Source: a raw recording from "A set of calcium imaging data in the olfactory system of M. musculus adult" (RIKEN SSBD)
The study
The authors use in vivo two-photon GCaMP imaging at several levels of the adult mouse olfactory system, from sensory neurons to mitral/tufted cells, to compare activity during nasal airflow (natural breathing, artificial sniffing or continuous flow) and during odors at several dilutions.

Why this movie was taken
It is one of a series of short scans of the dorsal olfactory bulb in an anesthetized mouse, showing mitral/tufted cell dendrites in glomeruli with the calcium indicator GCaMP3 (brighter when calcium rises). No odor is listed; sniff times and the type of airflow are not given. Both panels show the same 509 x 56 µm strip (0.66 µm per pixel, enlarged 3x). Top, gray: lightly smoothed fluorescence. Bottom: dF/F against the mean of the whole movie, 5 µm blur: black no change, red to yellow to white above the mean, blue to cyan below it. There are 120 frames, 0.061 s apart, from 0.0 to 7.3 s. Colors show departure from the movie's average, not from a resting baseline; motion and bleaching are uncorrected, and detector offset is not subtracted. Another strip in the series has the same caption.

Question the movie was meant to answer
Without a listed odor, does fluorescence in mitral/tufted dendrites change over time, and if so where and with what timing?

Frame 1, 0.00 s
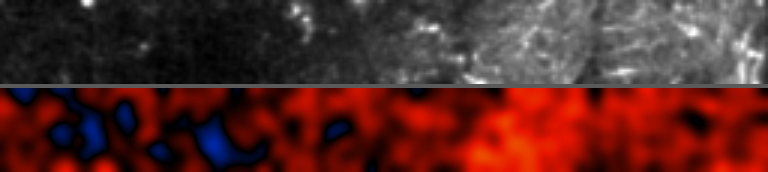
Mitral and tufted cells, the output neurons of the olfactory bulb, each send an apical dendrite into a glomerulus, where it branches into a tuft. There, axons of sensory neurons sharing one odorant receptor release glutamate onto it, while periglomerular and short-axon cells shape the response. Calcium enters the tuft through voltage-gated channels and NMDA receptors, and GCaMP3 reports this with a lag, decaying over hundreds of milliseconds. From other work, olfactory sensory neurons also respond to the mechanical force of airflow, so breathing alone can drive some glomeruli. The recording asks whether such drive appears here without a listed odor.

At the start, GCaMP3 resolves fine, tangled processes in two densely labelled neuropil territories split by a narrow dark gap, probably neighbouring glomeruli; the rest of the strip is dim with a few bright spots. Calcium signal is already above the movie average across the labelled neuropil, most strongly and evenly in the territory on the dim side of the gap. That tuft may have been caught during or just after an input, but a single frame cannot separate this from bleaching that makes early frames brighter. The patchy highs and lows in the dim region are probably mostly noise on weak fluorescence.

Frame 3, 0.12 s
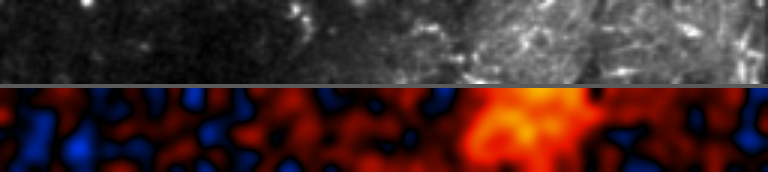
Calcium has risen to a plateau in the tuft of one glomerulus, the labelled territory between the dim region and the dark gap, so its mitral/tufted dendrites have probably just been driven. Its GCaMP3 signal rises by about half between 0.00 and 0.06 s, then holds nearly level to 0.12 s, and it stops fairly sharply at the gap, while the equally well-labelled neighbour slips back toward its movie average. This weakens bleaching as the explanation for this tuft, since bleaching can only dim it, and the fine processes hold their places, which argues against tissue motion. The mild early excess elsewhere, now fading, could still be bleaching or a decaying signal.

The rise spans most of the visible tuft, as expected if one receptor's sensory axons excite the dendrites of many sister cells together, with dendritic glutamate spillover and gap junctions probably helping to synchronize them. A sniff could supply that input, but so could spontaneous bursting within the glomerulus; without a breathing trace, one rise cannot tell them apart.

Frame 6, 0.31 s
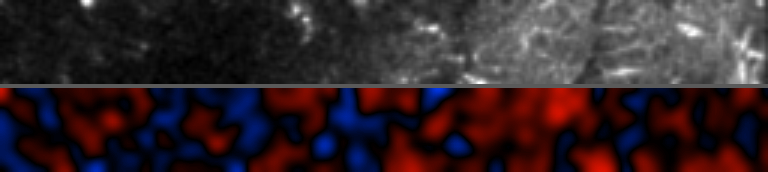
The drive to this glomerulus has ended, and its mitral/tufted dendrites are clearing their calcium. GCaMP3 fluorescence in the tuft falls at every step from 0.12 s and is only slightly above the movie average by 0.31 s, with the last clear excess on the side next to the dark gap. Sensory axons have probably stopped releasing glutamate, helped by its reuptake and by GABA from periglomerular cells, while pumps and exchangers remove calcium from the dendrites. Calcium itself may have dropped sooner, because GCaMP3 releases it slowly.

This rise and fall, confined to one tuft, is a brief transient rather than bleaching. The neighbouring glomerulus only flickers around its average, so the input was specific to one glomerulus. One short pulse would suit a sniff, but a spontaneous burst remains possible until its recurrence is known. The movie average includes active periods, so the tuft may still be above rest.

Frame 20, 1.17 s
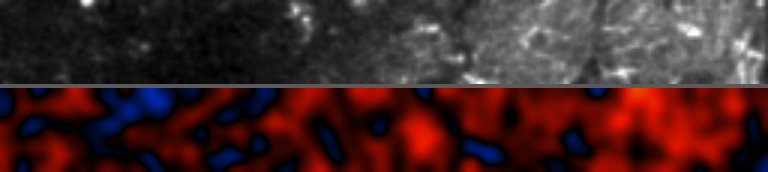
The first glomerulus is being driven repeatedly, at a breathing-like pace. After its transient at 0.06–0.12 s, calcium in its mitral/tufted dendrites climbs again to a peak at 0.49 s, again at 0.80–0.86 s, and weakly at 1.11 s. The peaks are roughly 0.3–0.4 s apart and shrink from one to the next. At the two clear repeats the rise fills the tuft and stops at the dark gap, with the neighbour near its average, so this is local input rather than a shared brightness change. Anesthetized rodents breathe at 2–4 Hz (PMC7378796), so sniff-driven sensory input is a natural candidate, although rhythmic bursting within the glomerulus could also keep this time. The shrinking peaks could reflect adaptation of the input, or a bleaching trend added to it.

By 1.11 s the dendrites across the gap, until now at or slightly below their average, have begun to brighten, and by 1.17 s they do so over most of their territory. The dimmer neuropil beside the first tuft, which also rose briefly at 0.43 s, brightens with them. The two glomeruli thus share this moment of input but differ strongly in size. Weak brightening elsewhere means a slight focus shift may contribute.

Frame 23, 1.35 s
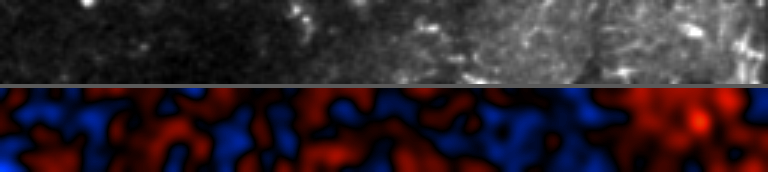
The two glomeruli recover at different speeds after brightening together at 1.11–1.17 s. Mitral/tufted dendrites across the gap keep raised calcium through 1.35 s, though it has fallen to about half of its 1.17 s peak, while the first tuft sinks from mildly above its average to below it, starting at 1.23 s. The neighbour's rise is therefore a sustained local event. The brief brightening elsewhere at 1.17 s faded a frame later, and the processes stay in place, so a focus shift now explains it poorly.

Slow GCaMP3 decay after one input is enough to explain the neighbour's signal: a half-decay near 0.19 s has been measured in cortical cells (PMC3465963), close to what is seen here. Continued sensory input or dendritic bursting remains possible. The first tuft's dip is probably its resting level, because the average includes its earlier transients. Short-axon cells could carry inhibition from the active glomerulus, but nothing here requires that. A shared sniff that drives the neighbour strongly and the first tuft only weakly would produce this difference without separate timing.

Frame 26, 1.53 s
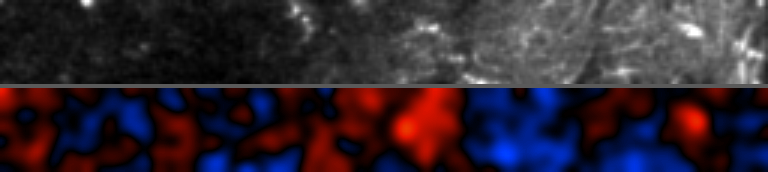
A third patch of neuropil, the dimmer one beside the first tuft on the side away from the gap, is now the most active. Its GCaMP3 signal rises broadly at 1.41 s, peaks about 1.47 s and holds at 1.53 s, filling the patch up to a fairly sharp border with the first tuft. Three frames of coherent rise make noise unlikely. It is probably a separate, weakly labelled glomerulus with its own receptor input.

The first tuft climbs back only to about its average at 1.47 s, then drops further below it. That small rise comes about 0.36 s after the one at 1.11 s, so the beat probably continues while this tuft's response to it is weak. If so, the third glomerulus is answering the same beat more strongly.

Across the gap, the mitral/tufted dendrites hold their calcium at 1.41 s, then lose it, and much of that territory is below average by 1.53 s. Only a spot at a bright structure, perhaps a thick dendrite or cell body, stays raised; slower calcium clearance there could explain this.

Successive inputs thus favour different glomeruli. Unequal responses to a shared sniff or independent spontaneous bursts both remain possible.

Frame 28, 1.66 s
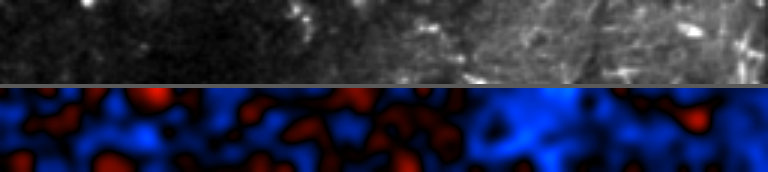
All three glomeruli are now returning to low activity together, a quiet interval after their staggered transients. The dim third glomerulus loses its calcium signal over two frames: GCaMP3 is still raised across most of the patch at 1.59 s, but is only a weak, broken excess by 1.66 s. Its input has probably stopped, leaving the dendrites to pump calcium out. The fall is quick for GCaMP3, but the peak was small and noise on this weak fluorescence may sharpen it.

The first tuft sinks further below its average, and the territory across the gap joins it almost throughout. This is probably their resting level; active inhibition could also silence the dendrites, but need not be involved. The processes stay in place, so a focus shift is an unlikely cause.

The bright structure across the gap stays raised while the neuropil around it is low. It may be a tufted cell body or thick dendrite, where a larger volume relative to membrane slows clearance, or it may still be firing.

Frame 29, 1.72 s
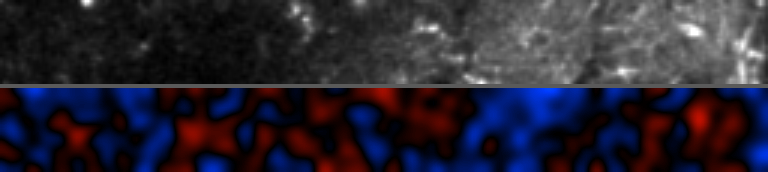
The quiet interval mostly continues, with no clear new transient. The first tuft's mitral/tufted dendrites remain below their average; their GCaMP3 deficit is shallower than at 1.66 s and patchy near the dark gap, but one small step upward cannot be told from flicker. The third glomerulus shows only a broken excess, similar to the noise in the dim neuropil beyond it, so its transient is probably over.

Across the gap, the neuropil around the persistently raised bright structure goes from mostly below average to weakly above it, while the territory's far edge stays low. Slow clearance in a cell body or thick dendrite would not raise calcium around it, so if this lasts, renewed sensory input or dendritic firing would be more likely. For now it is a single weak frame, and a brightness fluctuation or slight focus shift could also explain it.

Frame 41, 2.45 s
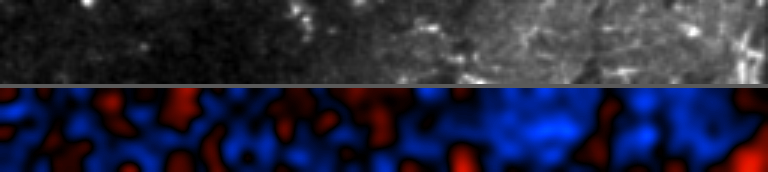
The third glomerulus and the first tuft are both driven again, while the territory across the gap stays mostly quiet. GCaMP3 in the third glomerulus rises at 1.84 s, peaks at 1.90 s, about 0.4 s after its last peak, weakens by 2.09 s and breaks up by 2.33 s. The first tuft's mitral/tufted dendrites climb over the same frames, from their 1.66 s low to slightly above average at 1.84–1.90 s. That climb of about 8% is as large as the one at 0.86 s, so this is a real input starting from a lower level. A weaker rise follows at 2.21 s, then the tuft sinks, reaching a deep low at 2.45 s.

The peaks at 1.47, 1.90 and 2.21 s continue the 0.3–0.4 s beat in the first tuft, and the two glomeruli rise together near 1.9 s. A shared breath would do this more simply than separate bursts.

Across the gap, the weak rise at 1.72 s did not develop into a territory-wide transient, so it was probably fluctuation. The dendrites there are mostly below average by 2.33 s, and the bright structure has finally lost its excess, consistent with slow calcium clearance or an end to firing.

The two small bright spots at 2.45 s lie on bright structures at territory edges, where slight motion could create them.

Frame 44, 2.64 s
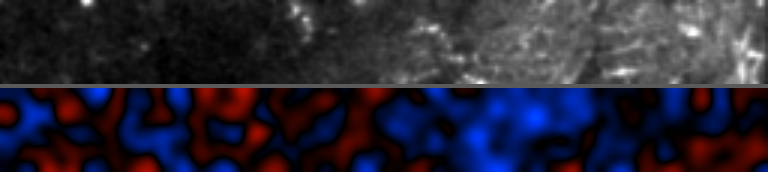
The first tuft is near its quietest: GCaMP3 in its mitral/tufted dendrites remains below its average in all four frames, with a shallow rise at 2.58 s that stays well under it. That small step comes about 0.37 s after the one at 2.21 s, so the beat may continue with very little drive reaching this tuft. Such a long low looks more like weak input between stronger ones than a brief wave of inhibition, though tonic GABA from periglomerular cells could hold it there.

The third glomerulus shows only a weak, broken excess at 2.52–2.58 s, gone by 2.64 s, which is no clear transient. Its response has therefore also faded after the peaks near 1.47 and 1.90 s; this speaks to the strength of its input and does not show that the beat has stopped.

Across the gap, calcium signal is raised at the territory's far edge, around its brightest processes. It spreads into nearby neuropil at 2.52 s, then shrinks by 2.64 s, while the rest returns from below average to near it. Lasting four frames, the edge signal is less easily dismissed as motion than I suggested; a few dendrites may be active locally, though slight focus drift there remains possible.

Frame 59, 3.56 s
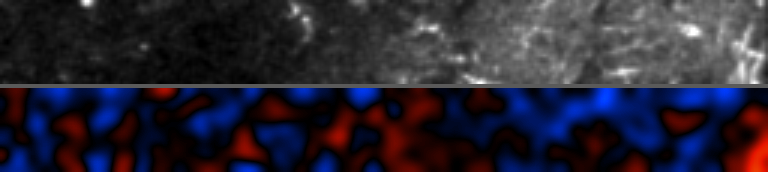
The two densely labelled glomeruli are strongly driven together, then recover at different speeds. GCaMP3 in the first tuft climbs about 13% in three frames, from a deep low at 2.76 s to a peak at 2.94 s, and mitral/tufted dendrites across the gap peak in the same frame. The first tuft is back below its average by 3.07 s, rises weakly at 3.19–3.25 s and sinks again, while the neighbour stays raised through 3.25 s. By 3.44 s both are mostly low.

A shared sniff could excite both, with longer input or firing in the neighbour. The common peak comes about 0.36 s after the shallow step at 2.58 s, so it fits the beat, with a much stronger response. The first tuft falls faster than the 0.19 s half-decay reported for GCaMP3 in cortical cells (PMC3465963), but it fell as fast after 0.49 and 0.86 s, and the tissue stays within about 0.2 µm of its place, so a focus shift is not needed to explain it.

A slanting process across the gap is raised from 2.70 s, before the common rise, and is brightest at 2.94–3.01 s. It is probably a single dendrite with its own firing, on top of the shared input.

At 3.56 s signal is raised at the neighbour's far edge, on bright processes: either local dendritic activity or slight motion.

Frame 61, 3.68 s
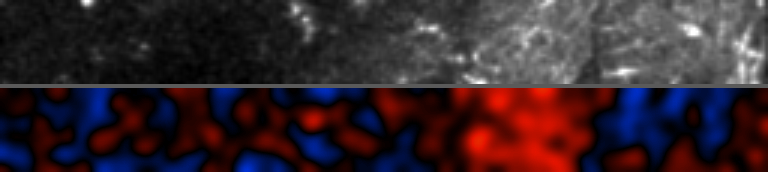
Sensory axons are probably driving the first tuft again, this time without the glomerulus across the gap. GCaMP3 in its mitral/tufted dendrites goes from mostly below average at 3.56 s to weakly raised at 3.62 s, then strongly raised across nearly the whole territory at 3.68 s. The rise stops at the dark gap, and the fine processes stay in place. The equally well-labelled neighbour remains mostly below average, which makes a focus shift or shared brightness change unlikely.

This rise comes about 0.74 s after the one at 2.94 s, with the weak rise at 3.19–3.25 s between them, so it fits two beats of roughly 0.37 s rather than a slower rhythm. The first tuft appears to be offered input at a breathing-like pace and to respond to it very unequally. Bursting within the glomerulus at that pace remains possible. The common rise at 2.94 s was not the start of lasting joint activity.

The third glomerulus is weakly raised at 3.62 s, then patchy. The neighbour's far-edge signal fades by 3.68 s, leaving its cause unresolved.

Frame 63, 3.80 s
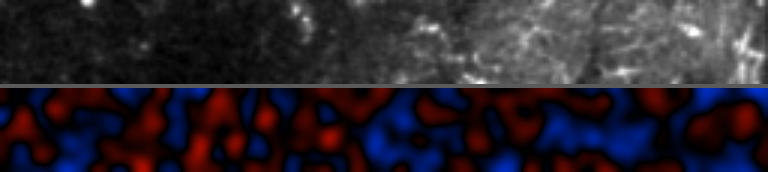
The input to the first tuft has stopped, and its mitral/tufted dendrites are clearing calcium. GCaMP3 falls in two steps, still raised across most of the territory at 3.74 s but only a weak mix around average by 3.80 s. Sensory axons have probably stopped releasing glutamate, or a dendritic burst has ended, leaving pumps and exchangers to remove the calcium.

Dropping within about 0.12 s is fast for GCaMP3, but the tuft's quiet level lies below its average, so the recovery is probably incomplete. Noise may also sharpen the fall. Because the neighbour stays mostly below average throughout, a shared focus shift explains the drop poorly.

The side next to the dark gap is lowest now, whereas it kept the last excess at 0.31 s, so no part of the tuft consistently clears more slowly. The third glomerulus is patchy, then mostly below average, without a transient. Across the gap, only a weak excess persists toward the far edge, still unresolved between local dendritic activity and motion.

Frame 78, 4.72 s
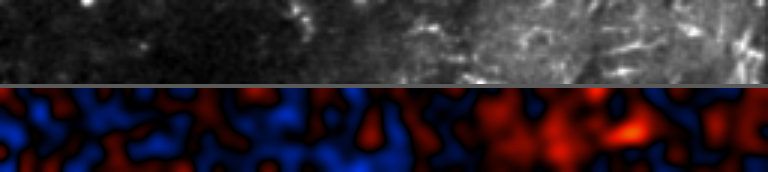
The first tuft keeps receiving input at a breathing-like pace, first weakly and then more strongly, while part of the neighbour becomes active on its own. After its transient at 3.68 s the first tuft shows a small rise at 3.99 s, then sinks below its average across nearly the whole territory by 4.11–4.29 s, so the 3.80 s level was an incomplete recovery. GCaMP3 in its mitral/tufted dendrites then climbs about 6% to just above average at 4.42–4.48 s, dips, and is raised over most of the tuft at 4.72 s. From 3.68 s these peaks are about 0.3, 0.4 and 0.3 s apart, so the roughly 1 s between the two conspicuous rises holds two smaller ones. A sniff rhythm with uneven responses fits this better than isolated bursts.

Across the gap, the far part of the territory rises broadly at 4.54 s and is weaker by 4.72 s. The strongest signal then lies near the gap, on a slanting process that brightens from 4.60 s and now stands out. One dendrite may be firing there, but a slight focus shift could also reveal it. The third glomerulus shows no clear transient.

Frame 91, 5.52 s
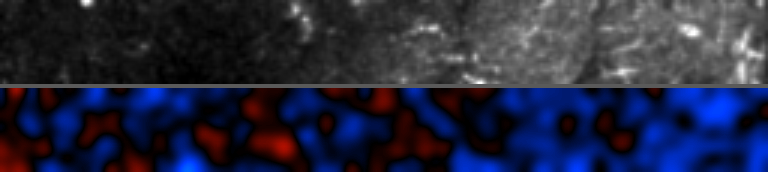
A single dendrite across the gap probably fires, or keeps its calcium high, for about half a second while most of its glomerulus is quiet. GCaMP3 signal follows the slanting process from 4.72 to 5.21 s, staying near 10% or more in almost every frame, even as the surrounding neuropil falls below average at 4.85 s. A side branch brightens with it at 5.09–5.15 s, and it fades by 5.40 s. It stays bright across more than one of the first tuft's beats. Such a local signal could come from one mitral or tufted cell's own firing or a few local synapses. Neighbouring bright processes stay in place, but a slight change of depth along this one process remains possible.

The first tuft loses its 4.72 s rise by 4.85 s, then is raised almost throughout at 5.03 s and again at 5.34–5.40 s. Each rise comes about 0.3 s after the one before, so the beat runs through this whole interval, and breath-paced sensory input would supply it simply.

By 5.52 s both densely labelled glomeruli are below average, probably between inputs, though a small sideways shift of the tissue, about 0.2 µm, may affect this frame.

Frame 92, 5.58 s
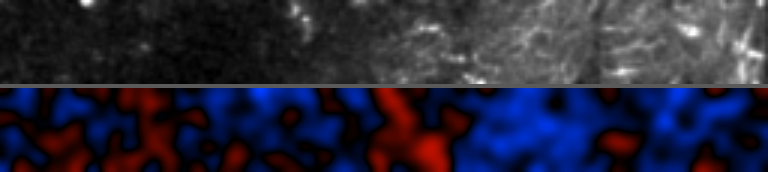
The third glomerulus is probably receiving input again while the first tuft rests. GCaMP3 in its weakly labelled mitral/tufted dendrites goes from a faint, broken excess at 5.52 s to a coherent, moderate rise over much of the patch, ending fairly sharply at the border with the first tuft. The first tuft moves the other way and is now below its average almost throughout. The same opposition appeared at 1.53 s, which supports separate inputs to the two glomeruli, or separate strengths of response to a shared one. Short-axon cells could carry inhibition between them, but the first tuft was already falling, so simple calcium clearance is enough.

The small sideways shift of the tissue at 5.52 s has eased, yet the first tuft stays low, so its loss of calcium is probably real. Across the gap, the dendrites stay mostly low but recover slightly at the far edge, so part of their earlier dip may have been movement. The third glomerulus's rise is a single clear frame on dim fluorescence and still needs to persist.

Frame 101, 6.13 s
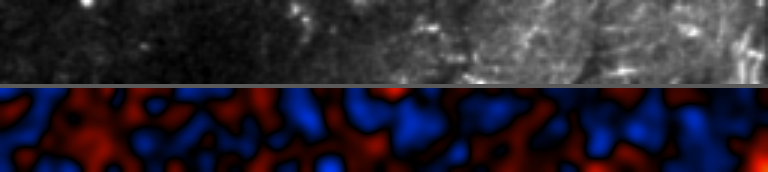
The first tuft rests for about half a second and then starts to recover, while the third glomerulus finishes a short transient. GCaMP3 in the third glomerulus is still coherently raised at 5.64 s but near or below its average by 5.77 s. That second clear frame makes its rise more likely to be real input, briefer than the one near 1.5 s.

The first tuft's mitral/tufted dendrites stay below average almost throughout and nearly level until 5.95 s, when most of the strip is low. One beat or more passes here without any rise, so either the input failed or these dendrites did not respond to it. Their deficit eases at 6.01 s and breaks into a weak mix around average by 6.13 s. Calcium is probably beginning to rise with a new input, as in the climb before 4.72 s.

Across the gap there is no territory-wide transient. Signal at the far edge, on bright processes, persists from 5.83 s; a few dendrites may be active, though small shifts there remain possible.

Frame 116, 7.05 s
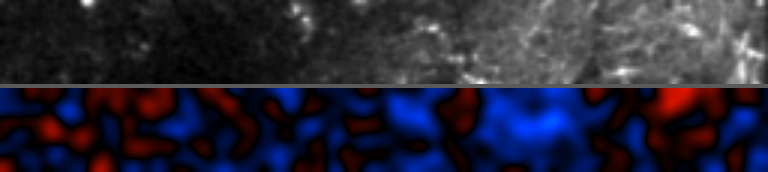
The first tuft has been driven three more times and is now at rest. GCaMP3 in its mitral/tufted dendrites is raised over most of the territory at 6.20–6.26 s, falls back near its average at 6.32 s, is raised over nearly all of it at 6.44 s, and after clearing by 6.69 s rises again at 6.81–6.87 s. At 6.44 s the rise stops at the dark gap while the neighbour is mostly below average and the third glomerulus falls, so shared movement explains it poorly. By 7.05 s the tuft is well below average.

These peaks are about 0.2 and 0.4 s apart, close to the 0.35 s pace of earlier rises given frames 0.06 s apart and noise on each peak. The beat has therefore resumed after the missed one near 5.7 s. The quick fall after 6.87 s resembles those after 0.49 and 3.68 s, so it needs no focus change.

Across the gap, weak brightening at 6.87 s is followed by a small patch of neuropil beside the bright structure that grows from 6.93 to 7.05 s. It may be a locally active dendrite, but so small a patch could also come from slight movement.

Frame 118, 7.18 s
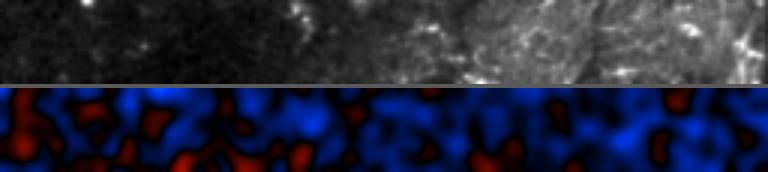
All three glomeruli are nearly quiet together, with little new input reaching their mitral/tufted dendrites. Across the gap, GCaMP3 falls to mostly below average at 7.12 s and stays low at 7.18 s. The excess in the small patch beside the bright structure is gone in a single 0.06 s step, faster than GCaMP3 normally releases calcium, so the 7.05 s signal was more likely a fluctuation or slight focus change than the locally active dendrite I suggested.

The first tuft's deficit becomes shallower in both frames, by about 3% in all and over most of the territory. It comes about 0.3 s after the 6.87 s rise, where the next beat would fall, so it may be a weak response to one, as at 2.58 s; it does not bring the tuft above its average. The third glomerulus stays mostly below average.

This shared low resembles the quiet interval at 1.66 s and probably reflects weak input between stronger ones. Inhibition is not needed to explain it, although accumulated bleaching could lower these late frames slightly everywhere.

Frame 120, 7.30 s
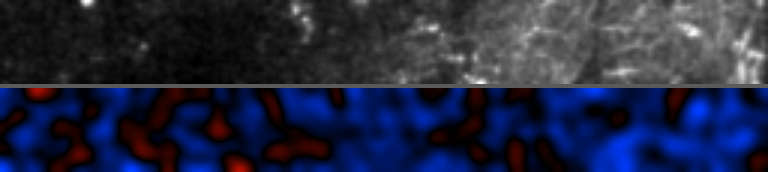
The three glomeruli stay low to the end of the movie, so the shared quiet now spans four frames, from 7.12 s. Across the gap, GCaMP3 in the mitral/tufted dendrites remains below average almost throughout, while the fine processes hold their places, so lasting low calcium fits better than brief movement. The first tuft keeps a shallow deficit; the small rise at 7.18 s did not grow. The third glomerulus also shows no coherent rise. Bleaching may add slightly to these late lows.

Over the whole movie, then, mitral/tufted dendrites do change calcium without a listed odor. The first tuft's transients recur about every 0.35 s, close to 2.8 Hz, with very uneven size and at least one missing beat. The neighbour across the gap responds to only a few of them and shows no clear rhythm of its own. This pace lies in the 2–4 Hz range of breathing in anesthetized rodents (PMC7378796), so breath-paced or artificially paced airflow acting on mechanosensitive sensory neurons is the likelier drive. Bursting cells within the glomerulus, which sensory input can entrain (PMC13116878), could set or strengthen the same rhythm; without sniff times, this recording cannot decide.

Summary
Mitral/tufted cells send apical dendrites into glomeruli, where sensory axons sharing one odorant receptor excite them and local interneurons shape the response. GCaMP3 reports the resulting calcium, with a lag. Three neuropil territories, probably separate glomeruli, produced brief transients of very different size.

The first tuft was driven about every 0.35 s (2.8 Hz). Its peaks fell near 0.06–0.12, 0.49, 0.86, 1.11, 1.47, 1.90, 2.21, 2.58, 2.94, 3.2, 3.68, 3.99, 4.4, 4.72, 5.03, 5.34, 6.2, 6.44, 6.87 and, weakly, 7.18 s, with rises from about 2% to 13%. The beat weakened between about 1.3 and 2.8 s, apart from 1.90 s, and no rise appeared from 5.5 to 6.0 s. Its neighbour across the dark gap responded to few beats: from 1.11 to about 1.4 s and from 2.94 to 3.25 s, each time rising together with the first tuft, and more locally at 4.5–5.2 s. The dim third glomerulus rose near 0.43, 1.17, 1.47, 1.90 and 5.6 s. All three were low near 1.66 s and from 7.12 s to the end. Pumps and exchangers probably cleared calcium between inputs.

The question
Largely answered for where and when. Fluorescence in mitral/tufted dendrites does change without a listed odor, as glomerulus-wide transients lasting a few tenths of a second. In the first tuft they are rhythmic, near 2.8 Hz, and the rhythm fills that territory and nearly vanishes across the gap. The clearest single examples are 0.06–0.12, 0.49 and 3.68 s, when the equally well-labelled neighbour did not rise with it. The tissue also rocks sideways by about 0.06 µm at the same rate, but equally under the neighbour, so movement does not explain a rhythm confined to one tuft. Another strip of the series with the same caption shows dendrites pulsing at the same rate.

This is the pace of breathing in anesthetized rodents, 2–4 Hz (PMC7378796), and airflow is known to drive many glomeruli (PMC13116878), so breath-paced or artificially paced airflow is the likelier cause. It is not proven: sniff times and airflow type are unknown, and bursting cells in the bulb could keep the same time. Bleaching may contribute to the strip-wide excess at 0.00 s and the low level at 7.30 s, and a small shift may affect 5.52 s.

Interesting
The beat is regular but the response is not: successive rises in the first tuft differ about fivefold, and some beats are missed. Varying breath depth, adaptation or changing inhibition could cause this. I am fairly sure of the rhythm, and unsure of the mechanism. A breathing trace would show whether small responses follow shallow breaths. Stopping nasal airflow would test the drive: bursts generated in the bulb should survive it.

Neighbouring glomeruli answer the same beats unequally, as at 1.11–1.53 s, when the neighbour and then the third glomerulus dominate. Different receptor mechanosensitivity, sniff latencies or lateral inhibition through short-axon cells could cause this. The unequal responses are well supported; inhibition is not. Silencing short-axon cells would test it.

A slanting process across the gap stayed raised from about 4.72 to 5.21 s while the neuropil around it was mostly quiet, and it was also raised around 2.7–3.2 s. One mitral or tufted cell may have fired apart from its sister cells. I am moderately sure, because its branches brightened together and nearby processes kept their places, but a change of depth could also reveal it. A calcium-insensitive second fluorophore would separate the two.

